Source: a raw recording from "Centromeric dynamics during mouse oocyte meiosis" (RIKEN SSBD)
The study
The collection contains confocal time-lapses on SUMO, PIAS ligases, Sgo2 and PP2A at centromeres, and on centromeric cohesion, in mouse oocytes. Rec8 is the meiotic cohesin subunit that separase cuts. In this group, dominant-negative PIAS (a SUMO ligase) is tethered to kinetochores via CENP-C through a Rec8 fragment that is, by its name, cleavable or non-cleavable (nc).

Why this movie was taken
It is one of several recordings in this group, four listed with each tether; this oocyte expresses mNeonGreen-PIAS(dn)-Rec8f(nc)-CENP-C. Left: fluorescence, maximum projection of 10 planes 2.6 µm apart; green is mNeonGreen on the fusion, magenta is H2B-mCherry (chromosomes). Right: transmitted light, middle plane only. 145 frames, about 5.58 min apart, 0 to 803.2 min; 0.119 µm per pixel, 30 µm field. The stage at the first frame and any drug treatment are not recorded. 21 frames are missing (black). Whole-field jumps are probably re-centring. Contrast is fixed per channel, so weak signal may be mostly background; smoothed, gamma 0.8, bleaching uncorrected. Depth is lost in the projection.

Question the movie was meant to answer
How do the chromosomes and the tethered green fusion behave over time in an oocyte carrying the non-cleavable tether? (Inferred from the record.)

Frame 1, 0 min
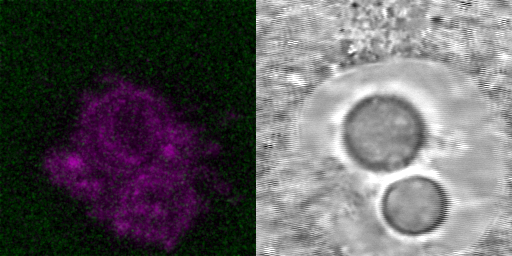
This mouse oocyte is still in prophase I arrest, with its germinal vesicle intact: transmitted light shows a smooth nucleus set off from the granular cytoplasm and holding two large, round nucleolus-like bodies. H2B-mCherry marks chromatin that has not yet condensed into separate bivalents. It spreads as a diffuse mesh that wraps the nucleolus-like bodies, leaving a dimmer core at the larger one, and its few brighter clumps are probably pericentromeric heterochromatin.

When an oocyte resumes meiosis, Cdk1 activity rises, the nuclear envelope breaks down, chromosomes condense and a spindle aligns the bivalents. Separase then cuts Rec8 along the arms, releasing homologues into anaphase I and a polar body, while Sgo2 and PP2A keep centromeric Rec8 dephosphorylated and uncut so sister chromatids stay paired until meiosis II.

Here CENP-C should carry dominant-negative PIAS to kinetochores, presumably to oppose SUMO ligation there. Because the Rec8 linker is non-cleavable, separase should not release the PIAS part at anaphase, so fluorescence at centromeres should persist.

For now the mNeonGreen fusion forms no distinct foci above the noise, so it is probably scarce, perhaps because translation has only begun; this frame cannot show whether it has reached centromeres.

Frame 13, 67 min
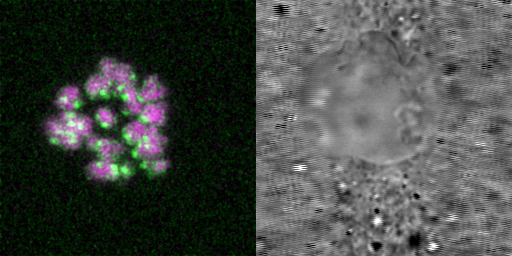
The oocyte has resumed meiosis and is now in early prometaphase I. The nuclear envelope broke down between 17 and 22 min: the smooth nuclear outline and both nucleolus-like bodies were lost, while H2B-mCherry chromatin gathered into dense, still tangled clumps. Rising Cdk1 activity probably drove both changes. Condensation continued, and the chromosomes have now resolved into compact bodies, probably bivalents, in a loose ring with one near its centre. They lie within a smooth, granule-poor zone, where in other mouse oocytes a microtubule ball pushes chromosomes outward; microtubules are unlabelled here.

The mNeonGreen fusion, still not clearly visible at 22 min, formed its first faint chromosome-associated foci by 28 min and bright ones by 39 min, as expected of CENP-C targeting to kinetochores. Many now face the ring's interior, perhaps toward forming microtubules. Because the foci appeared within about 10 min of envelope breakdown, improved access to chromosomes could explain them as well as ongoing translation. The tether is therefore in place well before separase would act.

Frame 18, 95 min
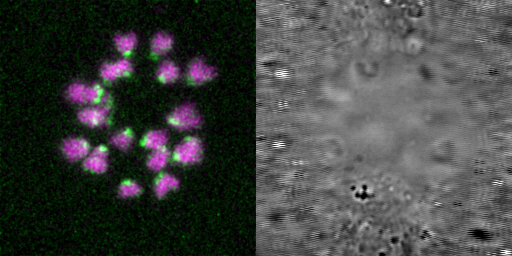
The oocyte is spreading its chromosomes outward, in mid-prometaphase I. The clumped ring has opened into about 17 distinguishable compact bodies, close to the 20 bivalents expected if some overlap in projection. The ring has widened steadily from roughly 14 to 18–20 µm, leaving its upper centre empty. The smooth, granule-poor zone has grown too, and its sharp rim has faded.

On most bivalents the mNeonGreen foci now lie on the interior-facing side, with arms pointing outward, which strengthens the earlier impression. In other mouse oocytes, a growing microtubule mass and chromokinesins push arms to its surface while kinetochores make lateral microtubule contacts. The same is probably happening here. With foci mostly on one side, few bivalents look bioriented, and no metaphase plate has formed.

The fusion remains focal, so the tethered PIAS(dn) has not visibly blocked condensation, individualization or this outward movement. Without a control, subtle delays cannot be judged.

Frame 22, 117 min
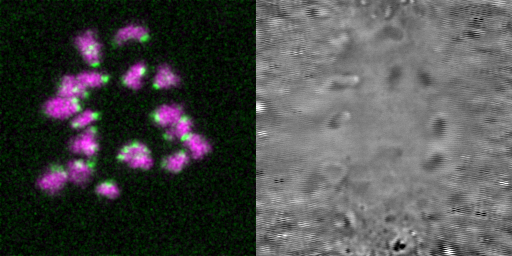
The oocyte is still in prometaphase I, but some bivalents have begun to reorient and perhaps stretch between their homologous kinetochores. At the top of the ring, a compact bivalent with its mNeonGreen fusion on the inner side at 106 min broadened to show separate inner foci at 112 min. It is now a bowed body with a bright focus at one end and a faint one at the other. A slender bivalent on the left side also carries foci at both ends. Unlabelled microtubules are probably starting to pull homologues apart while the chiasmata, held by arm cohesion, resist. Rotation seen in projection could mimic this, and these are only a few bivalents.

Most others still have inward-facing foci, and their ring has spread modestly, to about 20–21 µm, becoming less regular around an empty interior. There is no metaphase plate. In other mouse oocytes, stable biorientation comes later, after the spindle becomes bipolar and many attachments are corrected. The fusion stays at these foci, so the tethered PIAS(dn) has not prevented this movement.

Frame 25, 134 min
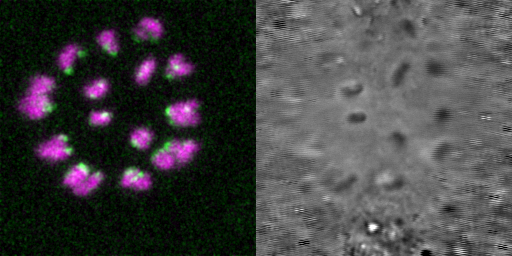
The oocyte is still in prometaphase I, redistributing its bivalents around what is probably the unlabelled microtubule mass. The clustered chromosomes on the left and lower sides have separated into a rounder, more evenly spaced ring, still about 21 µm across, so outward spreading has nearly stopped. Four bivalents now project inside it. Two slender ones moved a few micrometres away from the left flank over 17 min, with the mNeonGreen fusion near both ends in some frames.

In other mouse oocytes, bivalents form a belt around the young spindle before congressing. This ring could be such a belt viewed end-on, with a few bivalents starting inward. Alternatively, they slid over the top or bottom of a microtubule ball, which the projection cannot exclude.

The bowed bivalent at the top is compact again with inner foci, so my earlier suggestion of stretching was at most transient. Most peripheral bivalents keep inward foci, and stable biorientation is not evident. The tethered PIAS(dn) has not stopped this sorting.

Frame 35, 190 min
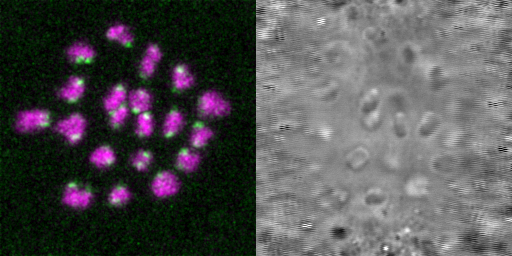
The oocyte has broken up its prometaphase ring and is probably beginning to organise bivalents along a shared spindle axis. The ring persisted until about 162 min, when a fifth bivalent had joined the inner group. By 173 min more had moved off the rim, and they now fill the once-empty interior. About 20 separate bodies can be counted, matching the expected bivalents, so homologues still appear paired.

Several inner bivalents, oriented in different directions at 145–151 min, turned roughly parallel by 178 min, some with the mNeonGreen fusion at opposite ends. Homologous kinetochores are probably being pulled toward opposite sides as the unlabelled microtubule mass becomes bipolar. Because that shared axis lies in the image plane, my earlier idea of a belt seen end-on now looks less likely.

Biorientation remains partial: many outer bivalents keep inward-facing foci, two sit far out on opposite flanks, and no plate has formed. The tethered PIAS(dn) has not prevented this reorientation.

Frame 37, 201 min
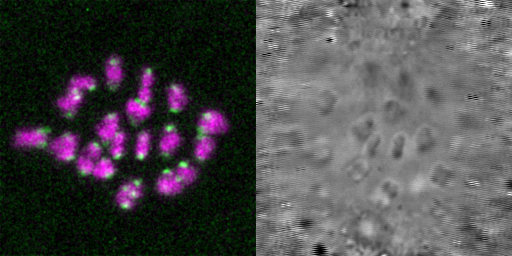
The oocyte has begun congressing its bivalents toward a shared equator, most of it as one quick step between 190 and 195 min. The chromosome array shortened from about 22 to 18 µm along the axis that the inner bivalents had adopted, while its width across that axis stayed near 25 µm. Bivalents at both ends moved inward, one on the lower left by roughly 4–5 µm.

Several, including the topmost, now lie along this axis with the mNeonGreen fusion near opposite ends, and one upper bivalent is drawn thin with a waist. Homologous kinetochores are probably gaining attachments to opposite poles of the unlabelled spindle while chiasmata resist. Tilting of the array could contribute to the shortening, but would not by itself redistribute foci.

This strengthens the case for an in-plane spindle axis, but congression is incomplete. The outermost bivalent on the left flank still points its foci inward, and there is no tight plate. The tethered PIAS(dn) has not blocked this early congression.

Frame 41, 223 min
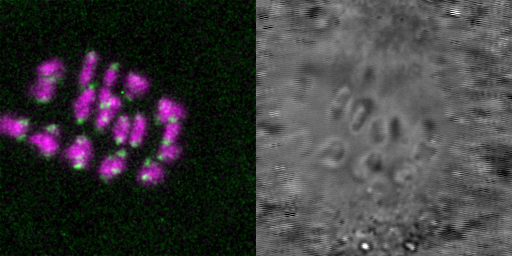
The oocyte is bringing more bivalents into line with the spindle axis, but congression is slow and uneven. By 212 min the slender inner bivalents were strikingly parallel, and several now carry the mNeonGreen fusion at both ends, supporting partial biorientation under tension. Their shared direction leaned by roughly 15–25° from the 201 min axis, so the unlabelled spindle has probably rotated slightly.

One bivalent on the upper left jumped about 4 µm outward between 201 and 206 min, then rejoined its neighbour by 223 min. Its focus faced the array, so its kinetochore may have led the return; unstable attachments could explain the excursion.

The array is now about 16 µm long along the axis, yet still over 21 µm wide and several bivalents deep, so no plate has formed. The outermost left bivalent, now cut by the field edge, remains crosswise with inward foci. Foci persist, and the tethered PIAS(dn) has not blocked alignment.

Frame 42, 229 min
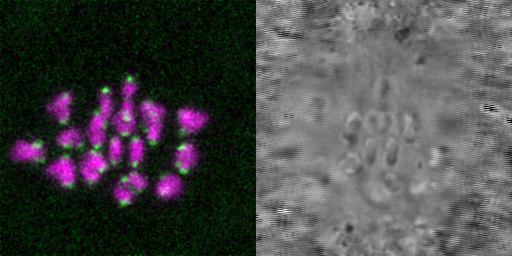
The oocyte is still biorienting its bivalents without having formed a plate, and most of the array has turned together. The slender inner bivalents now stand about 10–15° away from their lean at 223 min, still mutually parallel, so the whole unlabelled spindle probably rocked, although the oocyte itself may have rotated.

Beyond that shared motion, the stacked pair at the upper left separated and both bivalents seem to have moved 2–3 µm toward the equator. The outer one now carries the mNeonGreen fusion at opposite ends along the axis while its arms bulge outward, as expected if opposite poles are starting to pull on the homologues. The topmost slender bivalent is drawn thin with a bright focus at its leading tip, which suggests tension on intact chiasmata, though end-to-end overlap could mimic its waist.

The outermost left bivalent remains crosswise with inward foci, so it is probably not bioriented. The array is still about 15 µm long and 23 µm wide.

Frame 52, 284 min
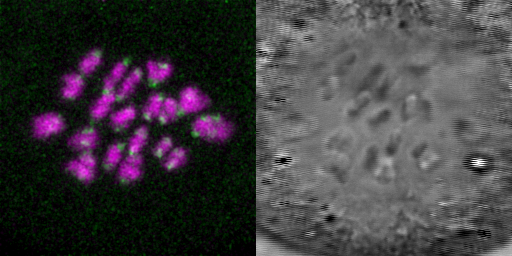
The oocyte remains in prometaphase I. Its spindle is still turning, but congression has stalled. The slender bivalents stayed within roughly 5–25° of upright until 273 min, then swung to a common lean of about 40° by 284 min. The flank bivalents shifted with them, so the unlabelled spindle probably rotated as a unit within about 11 min, although oocyte rotation is possible.

Along this axis the array is still about 17 µm deep, with bivalents in several tiers and no plate. Many inner bivalents carry the mNeonGreen fusion near both ends, but one moved out on the right flank by 268 min and now points its focus inward, so attachments there are probably still being corrected. In other mouse oocytes alignment also takes hours, so this is not clearly a delay caused by PIAS(dn).

The waisted topmost body at 229 min was followed at 240 min by separate bivalents, so it was probably an end-to-end overlap, which weakens my tension reading. About 19 bodies remain countable, with no sign of homologue separation.

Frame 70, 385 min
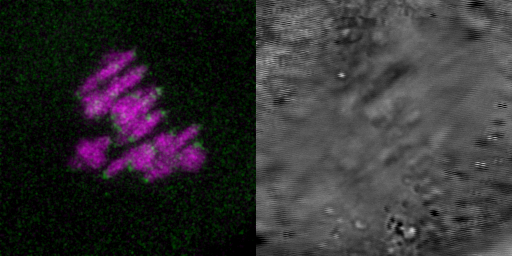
The oocyte has resumed congression and is approaching metaphase I, with most bivalents gathered in a slanting, plate-like band. Inner tiers began merging by 318–335 min, while stragglers stayed out on the right flank until about 379 min; by 385 min these had apparently joined the band. Excluding one bivalent, the array is now about 12 µm deep along the spindle axis, against about 17 µm at 284 min, and about 17 µm wide across it. The earlier stall was therefore temporary.

Several bivalents now lie parallel, with mNeonGreen foci at tips along both faces of the band, so most are probably bioriented. Their elongation may reflect tension on intact chiasmata, but end-to-end overlap could exaggerate it. The shared axis rocked back from about 45° to about 15–20° between 335 and 363 min, then swung to 50–60° within some 20 min as the band compacted. The granule-poor zone runs the same way, supporting spindle rotation.

One bivalent has stood apart toward the lower-left pole since about 290 min and still lags, so alignment is incomplete. Homologues have not visibly separated. The tethered PIAS(dn) has not blocked congression.

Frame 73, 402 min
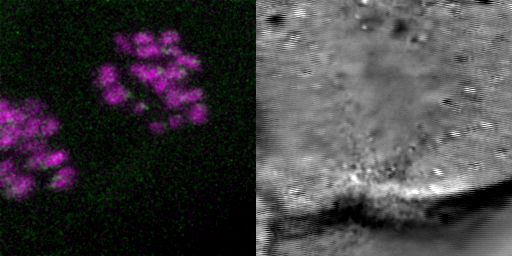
The oocyte has gone through anaphase I: its homologues have separated and travelled toward opposite spindle poles. By 390 min the band had pulled apart into shorter bodies, and the whole array lengthened along the spindle axis from about 14 to 21–22 µm. Many foci faced outward on both sides, as expected if kinetochores lead. The 396 min frame is missing. Now two chromosome groups lie at least 17 µm apart, the second cut by the field edge. The complete group holds roughly 18 compact bodies, close to the 20 sister-chromatid pairs expected.

Separase has therefore probably cut arm Rec8 and freed the chiasmata. The mNeonGreen fusion still marks some chromosomes, consistent with a non-cleavable tether, but its foci are fainter. A cleavable-tether oocyte from the same series also keeps dimmed foci just after anaphase, so persistence this early does not by itself show that the linker resists separase; bleaching, depth or partial loss could explain the dimming.

Anaphase began within minutes of a bivalent still lagging at 385 min. Mouse oocytes can divide with a few misaligned bivalents (PMC3898714), so this need not reflect PIAS(dn). No polar body is visible yet.

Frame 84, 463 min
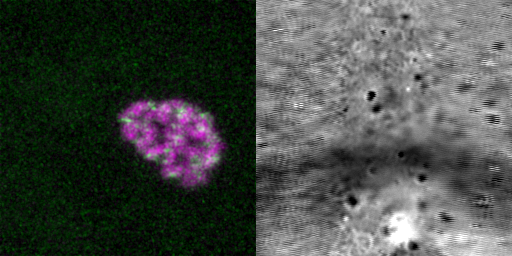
The oocyte has divided between its two chromosome sets, and the set now in view has gathered into one compact cluster, as expected in telophase I or early entry into meiosis II. By 407–413 min a cell boundary ran between the sets, so cytokinesis followed homologue separation within about 10–20 min. By 430 min the separate sister-chromatid pairs had packed into a rounded H2B-mCherry mesh about 10 µm across. At 463 min the cluster is more oval, roughly 12 by 8–9 µm, because it either turned or is starting to reshape. The chromatin remains dense and lumpy, with no sign of a nucleus; in other mouse oocytes, chromosomes stay condensed and proceed directly to a second spindle.

The mNeonGreen fusion now marks many clear foci across the cluster, brighter than at 402 min. Its earlier dimming was therefore not lasting loss. Packing of chromosomes, depth or orientation probably contributes, because a cleavable-tether oocyte from the same series also brightens as its chromosomes cluster. The fusion thus persists after anaphase I, as expected of a linker that separase cannot cut, but this recovery alone does not prove it, and newly made protein could contribute.

The sister set is out of view. Both cells extend beyond the field, so this cluster could belong to the oocyte or to its polar body.

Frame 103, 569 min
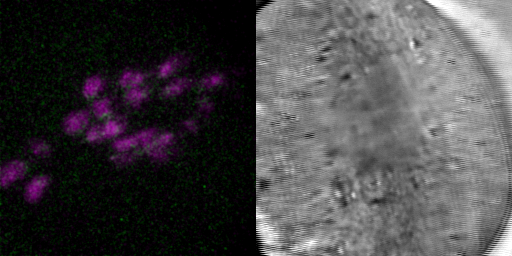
The two daughter cells now each hold a chromosome set, and the set in view is probably in meiosis II prometaphase, without a metaphase plate. The compact cluster loosened by 469–480 min into a ragged array beside the division cleft. By 502 min a second set had come into view across that boundary. The first cluster is probably the denser group left behind, which matches it in H2B-mCherry and mNeonGreen brightness and passed out of view after 524 min. The scattered set followed since then is therefore probably the sister set, not a later stage of the 463 min cluster.

This set was already scattered when first seen. It opened around a sparse interior by 547–552 min and now forms an elongated array in a smooth, granule-poor zone, probably an unlabelled spindle region, while three chromosomes stay 10 µm or so away. About 18–19 bodies remain countable, arguing against wholesale separation of sister chromatids, though overlap could hide singles. Its cell is only about 37 µm across in this section, so it may be an unusually large polar body or a cell cut off centre. Unaligned chromosomes nearly three hours after anaphase could reflect poor attachment or weakened centromeric cohesion; a PIAS(dn) effect needs controls.

The mNeonGreen fusion persists only as faint foci. Because this is probably the other set, at another depth, dimming since 463 min cannot be read as loss of the tether.

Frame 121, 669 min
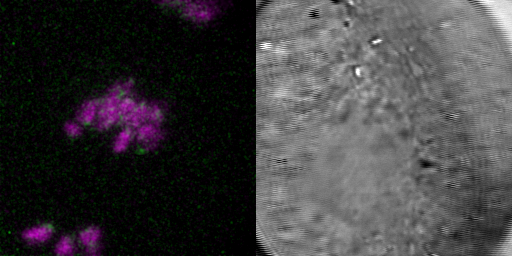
The chromosomes have drawn together into a compact, plate-like cluster, probably through meiosis II congression that is partial and uneven, while others have been left toward the two sides. The open array at 569–586 min had drawn into a dense H2B-mCherry mass by 619 min, and by 653 min this was a slanting band. It is now a bowed cluster about 12 by 8 µm.

The outlying chromosomes seen at 569 min stay on the lower-left side. A second group appeared on the opposite side: at 586–591 min a string of bodies trailed from the array toward the upper right, and after four missing frames a separate group stood about 11 µm out in that direction at 619 min. That group lies inside the same cell margin, so it probably left the array rather than belonging to another cell. Both groups are now about 16 µm from the cluster, approximately along its perpendicular axis, with a smooth, granule-poor zone between the cluster and the lower-left group. They could be chromosomes stranded near the poles of an unlabelled spindle. Poor attachment or weakened centromeric cohesion could explain stranding; overlap prevents a count that would reveal single chromatids.

The mNeonGreen fusion still forms weak foci, some on the sides of lower-left chromosomes facing the cluster. Tether therefore persists long after anaphase I, but a PIAS(dn) effect still needs controls.

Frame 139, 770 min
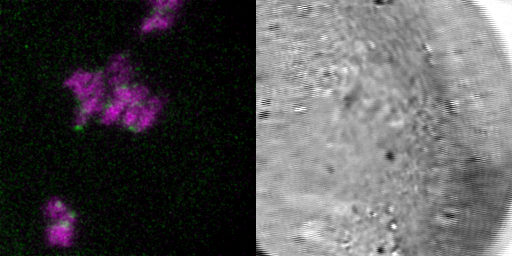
The oocyte or large polar body that holds these chromosomes has not completed alignment, and no second anaphase is visible. The central chromosomes packed more tightly by 703 min, but by 770 min the mass had loosened into uneven lobes, still about 12 by 8 µm.

At 759 min one small chromosome stood between the central mass and the upper group, about 6 µm from the mass centre. It is no longer separate at 770 min, when a lobe projects on that side, so it probably moved back. Such an excursion suggests that its attachment is unstable.

From 703 to 736 min, many clear mNeonGreen foci lined the face toward the smooth, granule-poor zone. At 770 min one chromosome protrudes toward it, focus first, probably pulled by unlabelled microtubules at its kinetochore. This one-sided arrangement weakens my reading of a congressing plate and suggests that attachments are largely unbalanced, although overlap could hide opposite foci.

The three lower-left chromosomes gathered by 703–720 min with foci facing one another, perhaps around a shared pole, yet stay about 15–16 µm from the main mass. The upper group has apparently moved closer.

The curved cell margin suggests a section only about 35–40 µm across, favouring a large polar body or an off-centre section. Foci persist six hours after anaphase I, but a PIAS(dn) effect still needs controls.

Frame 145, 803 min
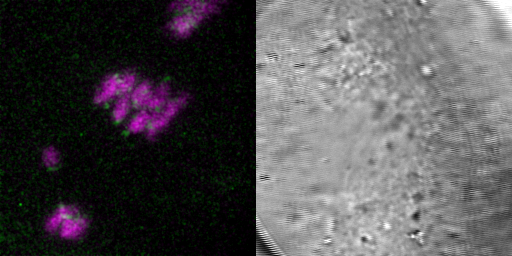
The chromosomes probably share one bipolar spindle that is aligning some of them and losing others toward its poles. The central chromosomes drew into parallel rods by 781–786 min, pointing along the line joining the two outlying groups. mNeonGreen foci mark their lower-left tips, with a few on the opposite side by 803 min, so balanced attachment looks partial. This revives the plate reading that I weakened at 770 min.

A slender chromosome pulled out on the upper side, stood about 6 µm from the centre of the mass at 781 min, reached back to it at 786 min, then apparently crossed and joined the upper group by 792 min. With the similar body seen at 759 min, this looks like repeated movement between the plate and that side, as unstable attachment would produce, and it places the upper group in the same cell. The focus-first protruding chromosome probably detached between 786 and 792 min, becoming the small body stranded below. By 803 min it lies about 12 µm from the plate, its focus facing the lower-left group.

Unbalanced attachment or prematurely separated chromatids could explain these escapes, but the central mass has not split, so anaphase II is not evident at the end. The tether persists; a PIAS(dn) effect still needs controls.

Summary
A mouse oocyte pairs homologues by chiasmata, which arm cohesin holds until separase cuts Rec8; protected centromeric cohesin should keep sisters paired until meiosis II. This oocyte began in prophase arrest and broke down its nuclear envelope at 17–22 min. Fusion foci appeared on chromosomes by 28 min and were bright by 39 min. Bivalents spread into a ring until about 162 min, then partly turned parallel, probably as the unlabelled spindle became bipolar. Congression began at 190–201 min, stalled as the array rotated, and produced a band by 385 min with one bivalent lagging. Homologues separated between 385 and 402 min, implying that Rec8 cleavage occurred, and a cell boundary ran between the two sets by 407–413 min. One set was compact at 430–463 min and loosened by 480 min. From 502 min the other set probably came into view, already scattered, in a cell about 37 µm across in section. By 803 min this set was probably in meiosis II, partly aligned, with outlying groups toward both presumed poles and no visible anaphase II. It may lie in a large polar body or in the oocyte.

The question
The movie answers this partly. The non-cleavable fusion formed chromosome-associated foci before anaphase I (28–385 min), remained at 402 min, was clear at 430–463 min and was still detectable at 803 min. This fits a linker that separase cannot cut, but does not prove it. Of two cleavable-tether oocytes examined from the same group, one also kept foci for over an hour after anaphase, brightened as its chromosomes clustered and lost them about two hours after anaphase; the other kept weak foci for hours. New protein, depth, clustering and bleaching therefore limit the reading. Chromosomes condensed, biorientated in part, congressed and separated at anaphase I despite the tether. Afterwards, alignment was poor (569–803 min). A second non-cleavable oocyte also had outlying chromosomes in meiosis II, whereas the two cleavable ones ended with compact groups. Two oocytes of each kind, perhaps viewed in different daughter cells, are too few to assign an effect of PIAS(dn) on timing, attachment or cohesion.

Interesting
1. Chromosomes escaped toward presumed spindle poles late in the movie. One protruded focus-first at 770 min and stood apart by 792 min; another moved out and back before joining the upper group by 792 min. Unbalanced attachment or premature loss of sister cohesion could explain this. So could an incomplete switch of sister kinetochores to bi-orientation, which requires separase activity at meiosis I (PMC8629431). The escapes are fairly certain, their cause is not. Kinetochore counts in chromosome spreads, Sgo2 and Rec8 staining, and more oocytes with each tether would test it.

2. Anaphase I began within about 5 min of a frame showing a bivalent still off the band, where it had stood since about 290 min. The checkpoint may have been satisfied or too weak to wait; mouse oocytes can divide with a few misaligned bivalents (PMC3898714). The timing is clear, but that bivalent's attachment is unknown. Imaging Mad2 with securin at shorter intervals would test this.

3. The bivalent array rocked and rotated as congression stalled (223–363 min), then swung again as it compacted. Spindle rotation might delay alignment, or merely accompany it; I am moderately sure the array turned, less sure the spindle did. Tubulin and cortical markers would separate spindle from oocyte rotation, and actin perturbation would test its source.

